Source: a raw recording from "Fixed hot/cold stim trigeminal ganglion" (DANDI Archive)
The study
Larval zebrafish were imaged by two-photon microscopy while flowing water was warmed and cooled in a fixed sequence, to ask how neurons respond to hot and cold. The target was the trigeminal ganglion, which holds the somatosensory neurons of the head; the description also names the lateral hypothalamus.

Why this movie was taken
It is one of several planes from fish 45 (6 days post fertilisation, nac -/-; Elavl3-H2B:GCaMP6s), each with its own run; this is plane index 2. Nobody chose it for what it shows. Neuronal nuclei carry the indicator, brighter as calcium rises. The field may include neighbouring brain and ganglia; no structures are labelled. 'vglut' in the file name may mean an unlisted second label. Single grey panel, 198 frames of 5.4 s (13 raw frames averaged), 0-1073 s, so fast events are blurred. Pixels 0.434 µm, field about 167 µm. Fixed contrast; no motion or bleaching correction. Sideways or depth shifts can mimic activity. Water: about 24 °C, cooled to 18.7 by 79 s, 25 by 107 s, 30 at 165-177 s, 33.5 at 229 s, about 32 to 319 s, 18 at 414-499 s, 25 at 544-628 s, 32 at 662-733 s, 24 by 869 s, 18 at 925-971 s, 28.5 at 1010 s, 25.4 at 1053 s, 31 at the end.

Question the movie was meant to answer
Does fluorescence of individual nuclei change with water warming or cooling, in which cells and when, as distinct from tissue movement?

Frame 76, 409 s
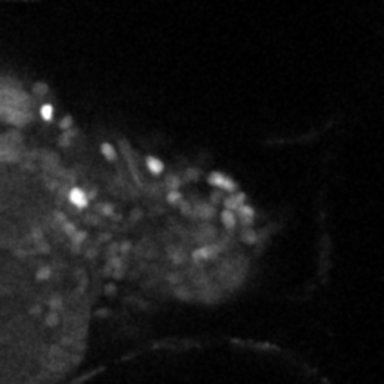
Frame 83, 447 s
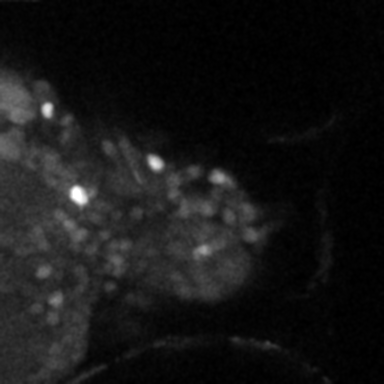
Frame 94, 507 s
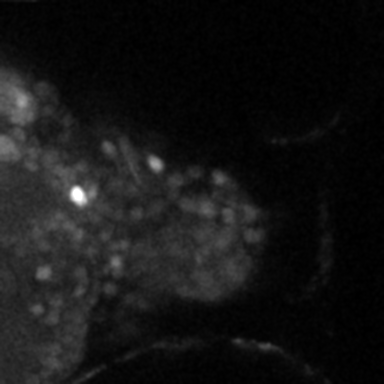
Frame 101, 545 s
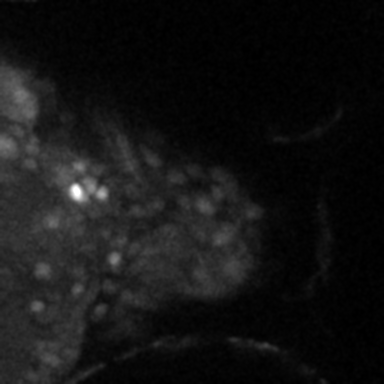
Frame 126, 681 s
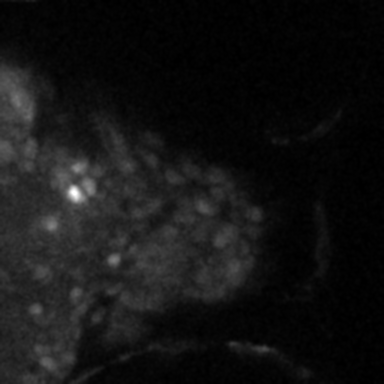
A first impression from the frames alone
Two neighbouring cold-excited neurons swap response strength between successive coolings. Frames: in the second cooling (398-425 s) the ganglion-margin neuron is very bright and its partner modest. In the third (915-948 s) the partner is very bright and the margin neuron modest. The margin neuron was also strong in the first cooling, when the partner was not evident. The streaks between them change little, and both cells were dim near 855 s in a focal plane resembling the cold hold. Inference: one cell may desensitise with repeated cold while the other sensitises, or they may be tuned to different features, since the third cooling paused near 24 °C and started its final fall from there. History-dependent changes in opposite directions in adjacent sensory neurons would mean that the population code for cold is not fixed over minutes.

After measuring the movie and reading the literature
One cold-sensing cell responds inconsistently to cooling
In one recording of a young zebrafish, two neighbouring cold-sensitive nerve cells traded places as the stronger responder between two coolings, but the fall in one was shared by most cells around it, and the rise in the other did not recur in three more recordings of the same fish.

What could not be tested comes first. No stimulus was repeated identically, no volume was imaged, and neither flow at the skin nor movement was recorded. The cause of what follows is therefore open.

Two nuclei flank thin streaks at the ganglion edge: M on the margin, P towards the brain. The first reader saw M dominate the second cooling and P the third. This is correct for one pair in one movie. Peaks above baseline for coolings one, two and three were 2.13, 1.83 and 0.87 for M and 0.14, 0.86 and 2.13 for P, with clipping that understates the swap. Non-responding tissue put the second and third coolings at nearly the same depth, and 12 of 12 matched frame pairs kept the swap. The streaks stayed nearly flat. Against this, both cells follow the depth index within each cooling (r 0.61 to 0.89), so their time courses may be partly shaped by focus. The first cooling could not be matched at its coldest point.

The proposed meaning, opposite plasticity in neighbours, came out against the count. Of 18 cold-responsive spots in this plane, 10 fell more than twofold from the second to the third cooling; M is at the median. P alone, 1 of 18, rose more than twofold. So M needs no explanation of its own. Over all six movies 42 of 96 spots fell and 12 rose, though neighbouring planes may count a cell twice, and fish 50 did not show the fall (3 down, 5 up of 25). A faster second cooling or adaptation could give the shared fall; neither was separated.

P's rise does not repeat. A nucleus at its place is present in 4 of 4 planes. Its response rose more than twofold from the second to the third cooling in 1 of 4 runs. In plane 1 depth-matched frames show the reverse, 2.19 against 0.33. In plane 3 it answered both, though depth differed; in plane 4 it answered all three, clipped. In plane 1 it fired in two bouts during one cooling.

The best reading, an inference, is a shared fall plus one irregular cell. It extends to P in this fish and no further. If the P-like nuclei in other planes are different cells, the failure to repeat would be false; centroid, size and streaks argue against that.

Averaging into 5.4 s frames could not create responses lasting over 50 s; a single plane can hide depth shifts, tested above. The nearest paper opened models adaptation and variety of cold endings (PMC4591370); mouse ganglion imaging reports reproducible recruitment by touch (PMC11058805). What is left as new is descriptive and small.

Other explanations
1. Opposite lasting history effects (P sensitises, M desensitises). About 8%. For: monotone order in Z2. Against: rise of P in 1 of 4 runs; Z1 reversed; Z4 P as full in the first cooling as in the third. M's fall is not special (10 of 18) and M is not monotone in Z1 or Z3.

2. Different stimulus tuning alone (cooling 2: unbroken, about 30 to 18 °C at about 0.15 °C/s; coolings 1 and 3 end from about 24 °C at about 0.10 °C/s). About 17%. For: it could explain the shared fall; P peaks at mid temperatures and goes quiet near 18 °C in cooling 2 of Z4. Against: nearly the same programme in every run gave different P responses; P fires at 18.1-18.3 °C in Z1; coolings 1 and 3 have similar final ramps but P answers only the third in Z2.

3. Depth or sideways shift. About 8%. For: P and M follow the depth index within coolings, and cooling 1 is poorly matched. Against, for coolings 2 and 3: 12 of 12 matched pairs keep the swap and streaks are steady.

4. A different, overlapping nucleus seen in other planes, so that the failure to repeat is false. About 7%. For: identity is positional. Against: constant centroid, area and adjacent streaks.

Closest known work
Nearest: PMC4591370 (passages opened), a model of TRPM8 cold nerve endings with recordings from mouse cornea. Same: adaptation by desensitisation, dependence on cooling rate, variability between endings. Differs: not the same cell varying over repeats, no neighbour swap. Left as new: only a descriptive case, one P-like larval zebrafish cell whose answer differs between coolings and runs.

PMC11058805 (passages opened): mouse dorsal root ganglion imaging; the same mechanical stimulus to the same receptive field reproducibly activates the same subpopulation. Same: primary sensory neurons over repeats. Differs: mechanical, mouse, reproducible outcome.

PMC9946826 (passages opened): mouse cortex; transient cool responses depend on onset rate, responses reliable within neurons. Differs: cortical.

PMC8320254 (passages opened): cold-silent mouse sensory neurons recruited in neuropathy. Differs: needs injury or drug.

No zebrafish trigeminal cooling paper was found in the searches.

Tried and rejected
- Focus as the cause of the cooling 2 / 3 swap: made unlikely by depth matching, though P and M do correlate with the index within coolings. Cooling 1 could not be matched at its coldest point.
- Sideways drift: corrected; swap remained.
- Raw data handling: 13 frames are averaged into 5.4 s, which hides single events but cannot invert responses lasting over 50 s. It is a single-plane excerpt of a volume, so a depth shift could change brightness (tested above). Fixed contrast clips peaks and shrinks the swap. The movie has no projection.
- Bleaching or gain: streaks and a neighbour steady.
- Sensitisation or desensitisation: not repeated in Z1, Z3, Z4.
- First population count included edge and noise spots; replaced by the stricter one, which showed M's fall to be shared.
- Z1 cooling 1 set aside: tissue displaced by up to 30 px. M in Z4 is crowded and probably another cell.

